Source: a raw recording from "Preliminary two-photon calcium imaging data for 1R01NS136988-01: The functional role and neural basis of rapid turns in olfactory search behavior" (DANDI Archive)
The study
The authors ask how mechanosensation contributes to estimating self-rotation during rapid flight turns (saccades) in Drosophila. They image the left and right GLNO neurons, described as relaying self-motion information through the paired noduli of the central complex to EPG compass neurons, which track heading. Tethered flying flies receive mechanical or visual stimulation simulating rotation at different speeds.

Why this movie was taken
It is one of many such sessions, here with mechanosensory stimulation of a 3-day-old female (sub-03; UAS-GCaMP7f;UAS-tdTomato x R76E11-Gal4). Two-photon imaging, 930 nm, of the two noduli, one above the other; which is the fly's left is not stated. Left panel: GCaMP7f, brighter with calcium. Right panel: tdTomato, activity-independent reference, same field. Channels were assigned from their dynamics because the file's labels appear swapped. The 59.67 s excerpt has 157 frames, about 0.38 s apart, each averaging 6 raw frames (15.7 Hz), so faster events are blurred. Background subtracted, smoothed, enlarged 4x, fixed contrast per panel; no motion or bleaching correction for this clip. Stimulus times, wing movements and scale are not available; the clip was not chosen for its content and may be uneventful.

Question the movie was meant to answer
Does GLNO calcium in each nodulus change during mechanosensory stimulation in flight, and how do the two sides compare?

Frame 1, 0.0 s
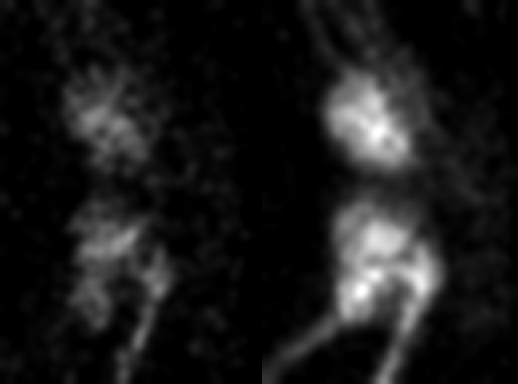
Each nodulus, a small neuropil in the central complex, is filled here by GLNO terminals, while the cell bodies and input arbors lie outside the field. Single-cell labelling in this driver line shows neurons with input arbors in the lateral accessory lobe and gall and boutons in the nodulus of the same side (PMC6283239), and the connectome places them onto PEN neurons (PMC9477501). PEN neurons are thought to push the EPG heading bump around its ring when left and right drive differ. The experiment asks whether mechanical cues simulating rotation, without the fly actually turning, load calcium into these terminals, and whether the two sides respond oppositely or together.

The tdTomato reference outlines both noduli, with neurites joining the lower one by two thick branches and fainter fibres running past the upper one. GCaMP7f shows both terminal fields at modest, broadly similar calcium, with neither side dominating. Within the lower nodulus, a band across the neuropil and one of the two branches are somewhat brighter, but noise and uneven arbor density or expression could explain that as well as local activity. GCaMP is weak or absent in the other branch, although tdTomato shows it is there. The pair is probably near rest or balanced tonic input, but one frame with no known stimulus time cannot establish a baseline.

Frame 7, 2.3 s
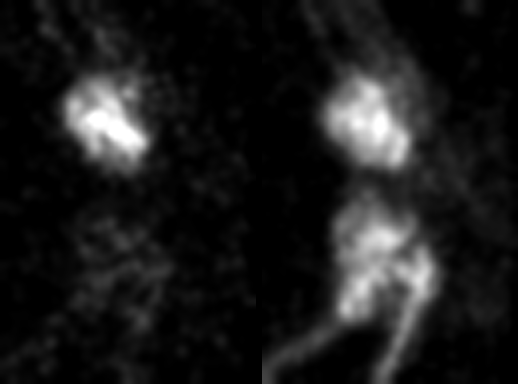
The two GLNO populations break from balance and move in opposite directions, as expected for a signal about rotation direction. Calcium in the upper nodulus jumps within one sample at 0.8 s, has mostly fallen back by the next one at 1.1 s, then surges higher at 2.3 s. The lower terminals dim at both peaks and partly recover between them, and their GCaMP-bright branch fades too, most at the second peak. tdTomato shifts by no more than about a seventh while GCaMP more than doubles in the upper nodulus, so movement or focus is an unlikely cause.

The fast rise and subsecond fall of the first event suggest a brief spike burst opening presynaptic calcium channels, followed by clearance. The lower side's dips imply tonic calcium that can be reduced, probably through inhibition or lost excitation. Such push-pull would unbalance drive to PEN neurons. A mechanical stimulus or the fly's own turn attempt could be responsible. The lower nodulus's brighter start now looks less like rest, and may be the tail of earlier activity.

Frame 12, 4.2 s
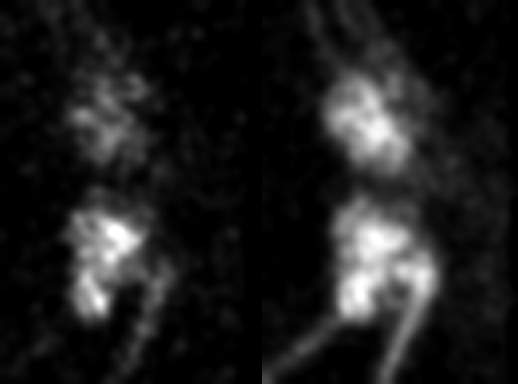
The GLNO pair reverses its imbalance, so push-pull now appears in both directions. Upper-nodulus terminals hold high calcium from 2.3 to about 3.4 s while the lower ones stay suppressed. Because the 0.8 s event mostly faded within one sample, this plateau implies continued spiking and calcium entry, not slow decay of the indicator. At 3.8 s the upper side falls as the lower begins to recover; by 4.2 s the lower terminals surge and the upper ones are dim.

The tdTomato signal in the lower nodulus brightens by about a fifth by 4.2 s, perhaps from GCaMP bleed-through, but GCaMP there rises about fivefold. The linked timing suggests reciprocal inhibition or opposite-signed inputs; a reversed mechanical stimulus, an attempted turn the other way or rebound from inhibition could each trigger the switch. PEN drive would probably tip to the opposite side: in walking flies, PEN calcium flip-flops between the noduli as the fly turns one way or the other (PMC5440168).

One lower branch brightens with its terminals, while the other stays faint, so that second branch may belong to differently active or non-GLNO cells.

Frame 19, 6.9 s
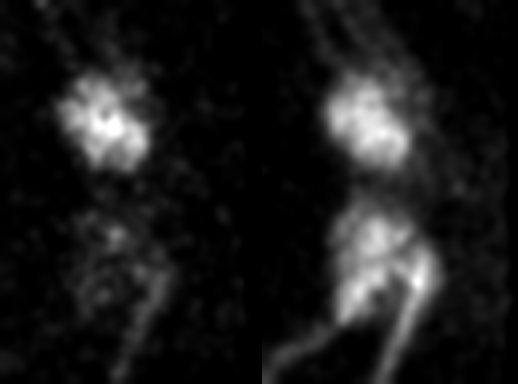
The GLNO pair completes a full cycle, swinging back to upper-side dominance after the lower terminals hold high calcium from 4.2 to about 5.7 s while the upper ones sink to near their dimmest. The lower plateau lasts roughly as long as the upper one from 2.3 s, which would fit alternating, timed stimuli of opposite direction, though one cycle cannot establish a rhythm.

This switch is graded. Lower calcium drains over about a second. At 6.1 s the lower side has lost about a third while the upper has barely changed; at 6.5 s the upper has roughly doubled from its floor and both are weak and nearly matched; then the upper terminals surge by 6.9 s as the lower ones fall further. The upper rise therefore begins while the lower side is still draining, so opposite inputs swapping or release from mutual inhibition could both explain it. The joint weakness at 6.5 s hints that lower drive ends slightly before upper drive becomes strong.

The GCaMP-bright branch stays visible at 6.1–6.5 s while its terminals fade, possibly because thicker neurites clear calcium more slowly.

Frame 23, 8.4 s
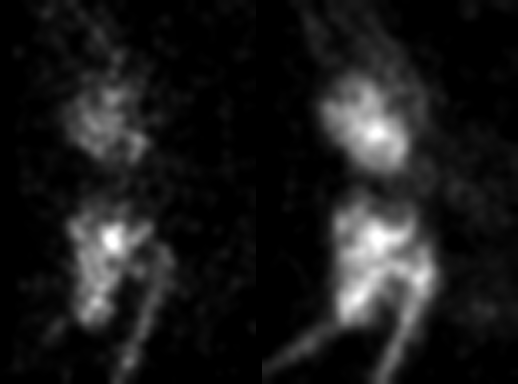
The GLNO pair flips again, repeating the 4.2 s switch. Upper terminals hold high calcium to about 7.7 s while the lower ones stay near their dimmest. At 8.0 s the upper side slips as the lower lifts weakly, and by 8.4 s the lower terminals surge while the upper ones fall to moderate calcium. Lower-side surges now lie about 4.2 s apart, and upper ones about 4.6 s apart, strengthening the case for a repeating stimulus, though self-generated alternation remains possible.

The upper-to-lower handover lacks the moment of joint weakness seen in the opposite direction at 6.5 s. Upper calcium is still clearing as the lower surges, so the lower neurons probably receive fresh excitation rather than waiting for the upper side to fall silent.

The lower hotspot also brightens in tdTomato, so dense arbor, a slight focus shift or bleed-through may exaggerate it, but not the opposite swings. GCaMP appears faintly along the other lower branch, weakening the idea that it is non-GLNO.

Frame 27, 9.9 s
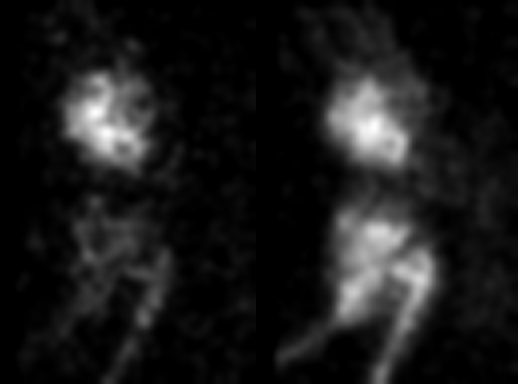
The GLNO pair swings back to upper-side dominance. Lower terminals stay active at 8.8 s, then lose calcium gradually through 9.6 s, as if their drive is weakening or adapting, yet still hold more than half of their peak. The upper terminals stay dim through this decline, then surge by 9.9 s as the lower ones drop sharply. A partial loss of lower activity thus does not release the upper side in proportion, which favours fresh excitation of the upper neurons, probably paired with inhibition or loss of drive on the lower side, though an exchange within a single sample leaves other orders possible. Lower tdTomato also dims slightly at 9.9 s, so a small tissue shift may exaggerate that fall, but it cannot explain the upper surge.

Unlike at 6.5 s, no moment of joint weakness is resolved. This lower-dominant phase is shorter than the previous one, and upper surges are now about 4.6 and then 3.0 s apart. The strict periodicity suggested at 8.4 s therefore looks weaker: variable stimuli or the fly's own turn attempts fit as well. The GCaMP-bright lower branch again outlasts its terminals.

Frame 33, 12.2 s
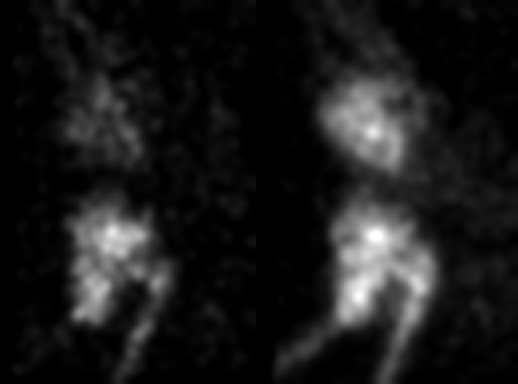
The GLNO pair makes its third upper-to-lower switch, following the same sequence as at 4.2 and 8.4 s. The upper terminals hold high calcium from 9.9 to about 11.5 s, their longest plateau so far, which points to maintained spiking. The lower terminals stay near their dimmest. At 11.9 s the upper side slips as the lower recovers weakly, and by 12.2 s the lower surges and the upper is dim. This tight, repeated handover fits one drive turning off as the opposite one turns on, possibly sharpened by inhibition.

Lower surges now lie about 4.2 and 3.8 s apart, while the upper ones vary more. A roughly 4 s alternating stimulus remains plausible, though self-generated turn attempts would also fit.

The GCaMP-bright branch stays faint during suppression and brightens with its terminals. tdTomato shifts slightly in the same directions, probably from bleed-through or slight motion, but far less than GCaMP.

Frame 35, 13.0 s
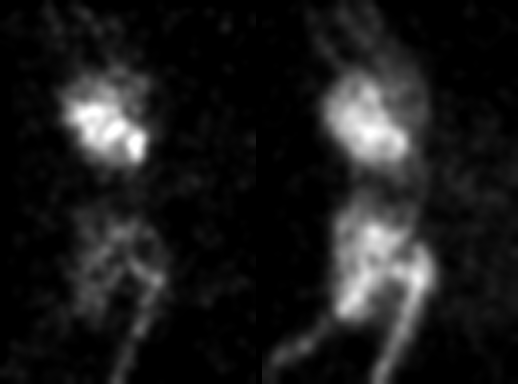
The GLNO pair flips back to upper-side dominance after the shortest lower-side phase so far, about 0.8 s from surge to surge. At 12.6 s the lower terminals have lost some calcium while the upper ones have clearly begun to rise, so both are moderately active and nearly equal. By 13.0 s the upper side surges and the lower falls to less than half of its peak. The joint weakness before the 6.9 s upper surge is therefore not a fixed feature. The overlap fits opposite-signed inputs swapping together, although a switch midway through one averaged sample would look similar.

Successive lower phases have lasted about 2.7, 1.5 and 0.8 s before the upper surge, which suits variable stimuli or turn attempts better than a regular alternation, despite the roughly 4 s lower onsets.

The brightest upper terminals coincide with dense tdTomato, so this need not be local activation. tdTomato shifts slightly, far less than GCaMP, and the lower GCaMP-bright branch again outlasts its terminals.

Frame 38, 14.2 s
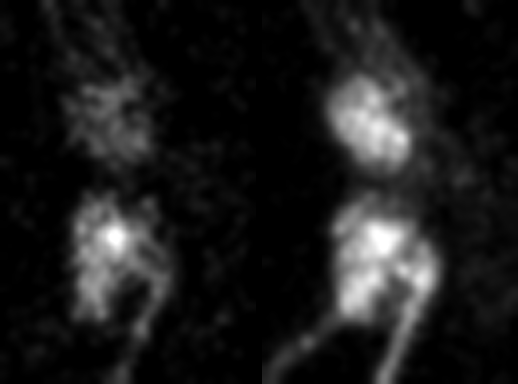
The GLNO pair switches back to lower-side dominance by the familiar handover, but after only about 1.2 s of upper dominance, the shortest such phase since the first brief event. Upper terminals hold high calcium through 13.4 s, then slip at 13.8 s as the lower ones begin to recover. By 14.2 s the lower nodulus surges and the upper is dim, though not silent. The same graded step has preceded all four lower surges, so a chance switch midway through one averaged sample is an unlikely explanation; calcium clearance and a progressive change in drive probably both contribute.

This lower surge follows the last by about 2.0 s, so the roughly 4 s rhythm I favoured at 12.2 s does not hold. Stimuli of varying duration or self-generated turn attempts now fit better. The lower hotspot, also bright at 8.4 s, overlaps the densest tdTomato, which brightens slightly too, so arbor density and a small focus shift may exaggerate it.

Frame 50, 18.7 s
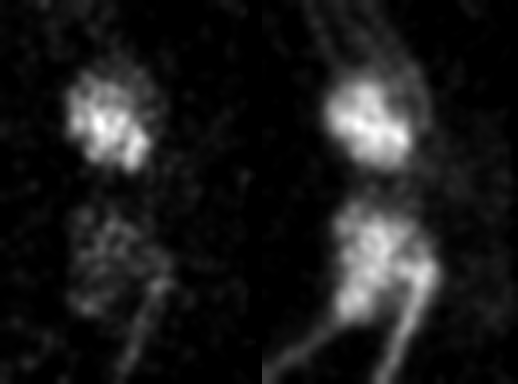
The GLNO pair falls quiet on both sides before returning to upper-side dominance, so the two populations are not locked in a seesaw. Lower terminals hold high calcium to about 15.7 s, halve by 16.4 s and are about as dim as the upper ones from 16.8 to 17.6 s, while tdTomato still shows both noduli clearly. Their drive has probably lapsed: no stimulus, no turn attempt, or adaptation to a sustained one.

The lower side then recovers to moderate calcium at 18.0–18.4 s without a preceding upper phase, suggesting weak fresh excitation, not rebound from upper-side inhibition. The upper terminals have begun to rise by 18.4 s, overlapping that recovery, and by 18.7 s they surge as the lower dim again. The upper side had stayed silent for over a second after the lower faded, clear evidence that it needs its own excitation.

Lower calcium at 17.6 s is about as low as during upper dominance, so the dips I attributed at 2.3 s probably to inhibition or lost excitation may need only the latter. Lower tdTomato dims slightly at 18.7 s, too little to explain the switch.

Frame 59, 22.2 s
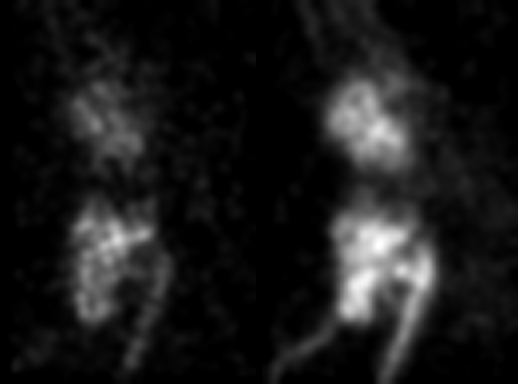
The upper GLNO population holds its longest active phase so far, at least 2.7 s, before the pair returns to lower-side dominance. After the 18.7 s surge, upper calcium sags through 19.1–19.5 s, then rebuilds and stays high from about 20.3 to 21.4 s. The drive therefore probably weakened and strengthened again, rather than adapting steadily.

The lower terminals keep losing calcium, reaching a deeper floor by 20.7 s than at 18.7 s, and their GCaMP-bright branch almost disappears. This floor lies only slightly below the 17.6 s minimum, so loss of excitation with slow clearance could account for nearly all of the dip; maintained inhibition remains possible but is not required.

Thin fibres above the upper nodulus show GCaMP at 20.3–21.4 s, suggesting some are GLNO neurites carrying the same activity. At 21.8 s the upper side slips while the lower is still at its floor, without the weak lower lift that preceded earlier switches; by 22.2 s the lower terminals have surged and the upper are dim. tdTomato shifts the same way, so bleed-through or slight motion may exaggerate the swing without explaining it.

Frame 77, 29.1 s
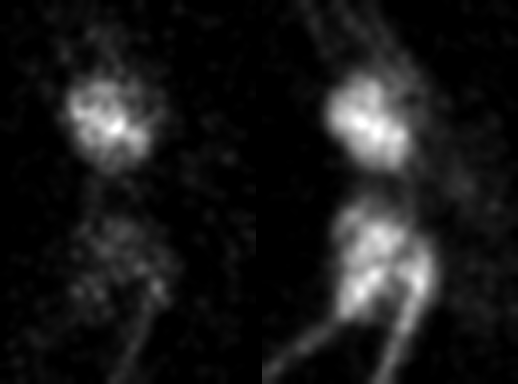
The GLNO pair passes through a second shared lull, a weak upper phase, a brief lower-side return and then a strong return to upper-side dominance. The lower terminals stay loaded with calcium through 24.9 s while the upper ones sink from dim at 22.2 s to nearly dark. This mirrors the deepening lower floor during the last upper phase, so each side probably loses residual calcium slowly, or is progressively inhibited, while its partner is active.

Lower calcium then collapses within about 0.7 s, and at 25.6–26.0 s both sides are near their floors, although the lower branch again outlasts its terminals. The upper terminals rise only at 26.4–26.8 s and only to moderate calcium, so their own excitation probably arrived late and weak; tdTomato dims in both noduli then, so a focus shift may understate the rise. By 27.2 s the lower side has surged again. At 27.9 s the upper partly rises while the lower is still high, a brief co-activation, but it fades; both sides are weak and nearly matched at 28.7 s before the upper surges at 29.1 s. Partial upper activity can thus start without taking over, which a strict mutual switch would not predict.

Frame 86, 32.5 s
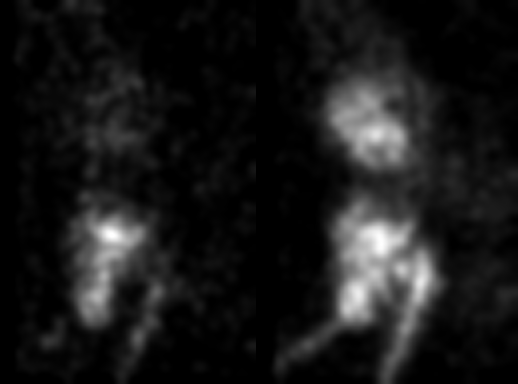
The GLNO pair switches to lower-side dominance, this time through a nearly quiet gap. The upper terminals hold high calcium for at least 2.3 s, to 31.4 s, which implies maintained spiking. The lower terminals and their branch keep sinking toward the floor, as in the long phase ending near 21.4 s, again fitting slow clearance or continuing inhibition. By 32.1 s the upper side has lost most of its calcium while the lower is still barely above its floor; at 32.5 s the lower surges within one sample.

My 8.4 s contrast between the two switch directions therefore does not always hold: either can include a lull. A lapse in upper drive followed by fresh lower excitation fits best, though rebound from inhibition with a short delay is possible.

Upper tdTomato has dimmed by only about a tenth at 32.1 s, when GCaMP has fallen by more than half, so a focus shift cannot explain the calcium collapse. Faint GCaMP in fibres above the upper nodulus at 31.4 s again suggests that some are GLNO neurites.

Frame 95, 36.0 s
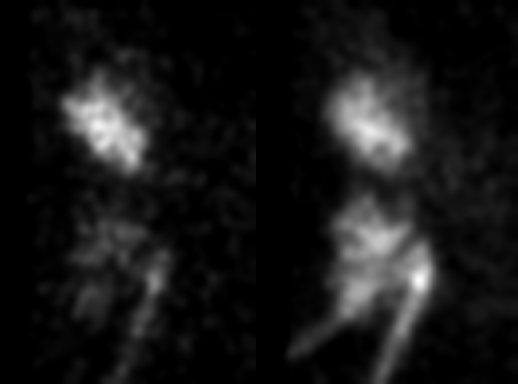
The lower GLNO population sustains its activity for about 2.7 s, then the pair flips back to upper-side dominance. Lower calcium does not simply decay from its 32.5 s surge: after peaking at 32.9 s it sags to a trough at 34.0 s, while tdTomato dims far less, and rebuilds by 34.8 s. As in the upper side's sag near 19.5 s, the excitatory drive probably weakened and returned. The upper terminals stay dim throughout, so a partial drop in lower activity does not release them. Their rise is already well under way at 35.6 s, when the waning lower side still holds moderate calcium, and is complete by 36.0 s. This overlapping handover, with no lull, fits opposite-signed inputs swapping together, although a switch midway through one averaged sample would look similar.

The GCaMP-bright branch lags its terminals at both ends: it is faint at the 32.5 s surge, stronger by 32.9–33.3 s, and still bright near its bend at 36.0 s after the terminals have dimmed. Slower calcium loading and clearance in this thick neurite would explain both delays, strengthening my 6.9 s suggestion. Lower-terminal tdTomato also dims at 36.0 s, so slight motion may exaggerate that fall, but not the upper surge.

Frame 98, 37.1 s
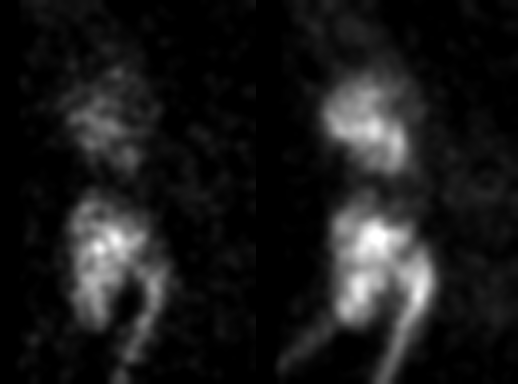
The GLNO pair hands over to lower-side dominance after roughly a second of upper activity, one of the shortest upper phases so far. The upper terminals stay loaded with calcium at 36.3 s while the lower ones sit near their floor. At 36.7 s both sides hold calcium, the upper falling and the lower rising, and by 37.1 s the lower nodulus dominates with the upper dim. The lower terminals therefore start loading before upper calcium clears, unlike the quiet gap at 32.1 s. This favours fresh excitation of the lower neurons arriving as upper drive ends, although a switch midway through one averaged sample plus slow clearance would also give an overlap.

The GCaMP-bright branch still holds some calcium left from the previous lower phase at 36.7 s, when its terminals have already doubled from their floor, and brightens by 37.1 s. After so brief a pause its loading lag cannot be separated from incomplete clearance. Lower tdTomato brightens at 37.1 s, so focus or bleed-through may exaggerate the final hotspot, but it changed little at 36.7 s, when the reversal had already begun.

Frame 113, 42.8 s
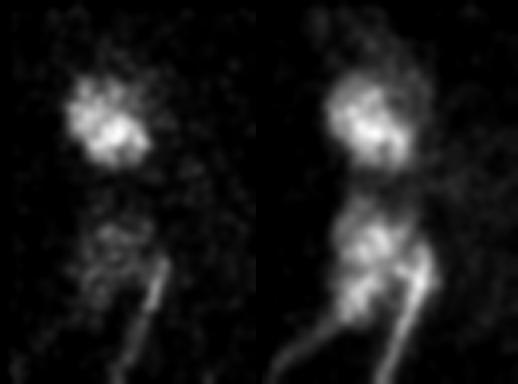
The lower GLNO population sustains the longest active phase so far from either side, about 5 s, before the pair flips back to upper-side dominance. Its activity comes in pulses: after a plateau to about 38.6 s, lower calcium drops to roughly half at 40.2, then again at 41.3–41.7 s, and rebuilds at 40.9 and 42.1 s. Repeated bursts or fluctuating drive are therefore more likely than slow decay or steady adaptation; tdTomato wavers by about a tenth with these pulses, too little to produce them. The upper terminals sink from dim to nearly dark by 39.8 s and barely stir during the lower troughs, so a partial lapse of the lower side does not release them. A prolonged one-sided stimulus or turn attempt could drive this, and would probably keep PEN input unbalanced.

The switch is graded: the lower terminals are strongly loaded at 42.1 s, at 42.5 s they have begun to fall as the upper rises, and by 42.8 s they are dim and the upper side is high. This fall is about as fast as the earlier ones at 6.5 and 25.6 s, so those need not reflect slowly waning drive. Lower tdTomato also dims, so a focus shift may exaggerate the fall, but not the upper surge. The lower branch again outlasts its terminals.

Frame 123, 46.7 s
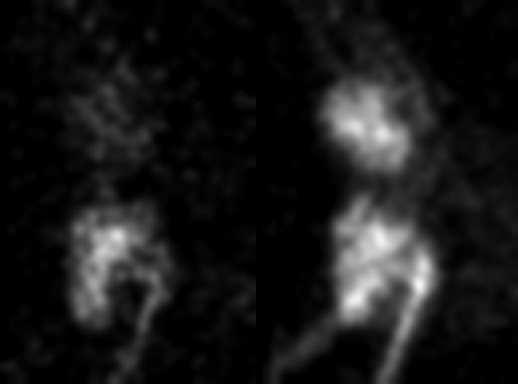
The upper GLNO population sustains activity for at least 3.1 s, its longest phase yet, but its drive wanes before the pair returns to lower-side dominance. Upper calcium peaks around 43.2 s, then declines through 45.9 s. Upper tdTomato dips at 44.0 and 44.8 s, so slight motion deepens part of this decline, but it has recovered by 45.5 s while GCaMP has not. Weakening stimulation or spike-rate adaptation would fit, and the gradual decline long attributed mainly to the lower side is evidently not unique to it.

The lower terminals barely stir during this decline. At 46.3 s the upper side has fallen to little above its dim state with the lower still near its floor, a near-lull like that at 32.1 s, and by 46.7 s the lower surges. Partial loss of upper activity therefore does not release the lower side in proportion; fresh excitation probably triggers the switch, although rebound with a short delay is possible.

After their fast drop by 42.8 s, the lower terminals reached near-background within about another 0.8 s, suggesting rapid loss of calcium entry followed by clearance. Their branch lags slightly at the surge.

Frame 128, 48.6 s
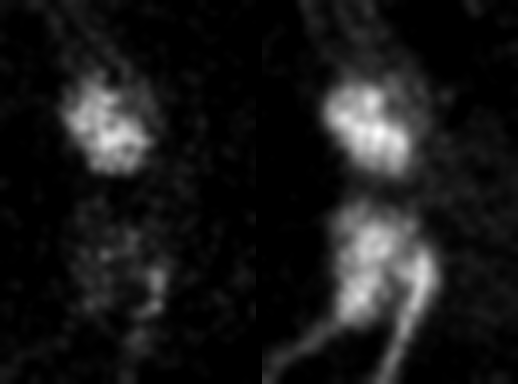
The GLNO pair returns to upper-side dominance after a lower-side phase of only about 1.5 s, in a graded, overlapping switch. Lower terminals stay loaded with calcium through 47.4 s, then lose about a third by 47.8 s while their tdTomato holds steady, so their drive is probably weakening or adapting. The upper terminals show no matching rise and are about as dim as ever at 47.8 s, so this partial decline does not release them.

At 48.2 s the upper side has loaded substantially while the lower, falling faster, still holds some calcium; by 48.6 s the upper is higher and the lower near its floor. As at 12.6 s, no quiet gap intervenes, which fits opposite-signed inputs swapping together, although a switch midway through one averaged sample would look similar.

The GCaMP-bright branch is clearest around 47.4 s, after its terminals peak, and a patch at its bend outlasts them, again suggesting slower calcium handling there. Lower tdTomato dims slightly at the end, far less than GCaMP.

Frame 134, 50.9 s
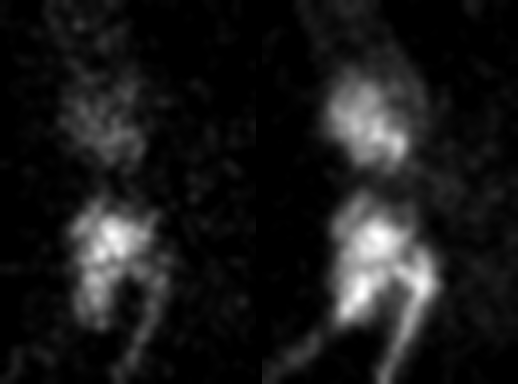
The GLNO pair hands over to lower-side dominance again after about two seconds of upper activity, and the upper drive strengthens before it ends. Upper calcium dips slightly at 49.0 s, climbs to its peak at 49.3–50.1 s, so spiking was probably maintained or renewed after the switch instead of adapting steadily. Upper tdTomato barely changes at 49.3 s as GCaMP jumps, which supports a real calcium rise.

The lower terminals lose their residual calcium and stay near the floor through 50.1 s. At 50.5 s they lift weakly as the upper side falls to moderate levels, and by 50.9 s they surge while the upper dims. This graded step again fits opposite-signed inputs swapping, possibly sharpened by inhibition. tdTomato shifts the same way by about a tenth at 50.5 s and further at 50.9 s, so focus or bleed-through may exaggerate both steps, but GCaMP changes several times more.

The lower branch has barely lifted at 50.5 s, when its terminals have doubled from their floor, and is still well short of its later brightness at the 50.9 s surge. This repeats the loading lag seen at 32.5 s.

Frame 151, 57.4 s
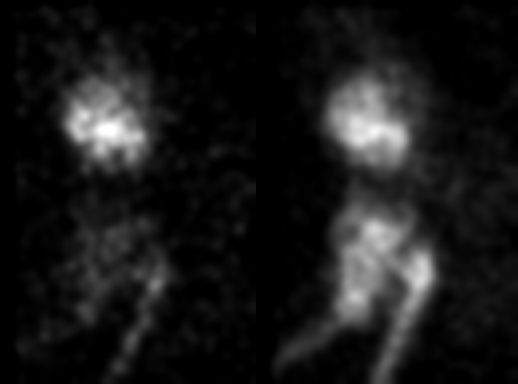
The GLNO pair lapses into quiet on both sides before returning to upper-side dominance, repeating the sequence of 15.7–18.7 s. Lower calcium halves by 52.4 s with tdTomato steady and rebuilds to a peak at 53.2 s, so spiking was probably renewed. It then drains through 54.3 s, and from 54.7 to 55.8 s both sides are near their floors. tdTomato still outlines both noduli, so drive has probably lapsed or adapted.

The lower terminals reload at 56.2 s and reach nearly full activity at 56.6 s with no upper phase beforehand, which favours fresh excitation over rebound from inhibition by the partner. The upper terminals stay dim through the lull and this reload, then rise at 57.0 s while the lower are still falling, and are strongly loaded by 57.4 s. They stayed silent for over a second after the lower side faded, again suggesting that they need their own input, and the final handover overlaps as at 12.6 s.

The GCaMP-bright branch outlasts its terminals at 54.3–55.1 s, fitting slower clearance. Lower tdTomato dims at 57.0–57.4 s, perhaps exaggerating the lower fall, but not the upper surge.

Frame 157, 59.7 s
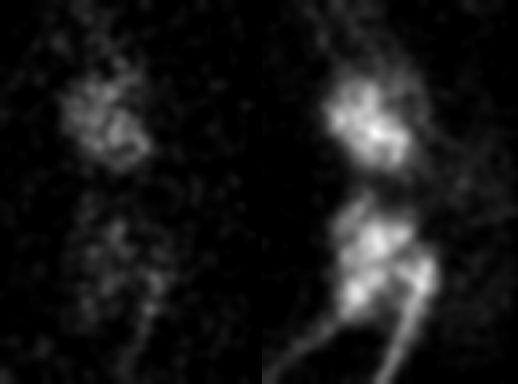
The upper GLNO population loses its drive without the lower one taking over, so the clip ends with the upper side fading and the lower at its floor. Upper terminals hold high calcium to a peak at 58.5 s, then drain over about 1.2 s to about half of that, still more than twice the lower side's level. Upper tdTomato stays strong, so this is a real calcium fall, probably from waning input or adaptation plus clearance.

The lower terminals remain near their floor even as the upper fade, which again argues against simple release from inhibition, although the clip stops before the upper side is quiet. Their tdTomato recovers from the 57.4 s dip while GCaMP does not, so that lower-side fall was mostly genuine. Fibres above the upper nodulus still show GCaMP at 59.3 s, fitting GLNO neurites that clear slowly, like the lower branch.

Across this minute the two sides mostly alternate, with shared lulls and brief overlaps. Without stimulus or wing records, mechanosensory drive cannot be separated from self-generated turn attempts.

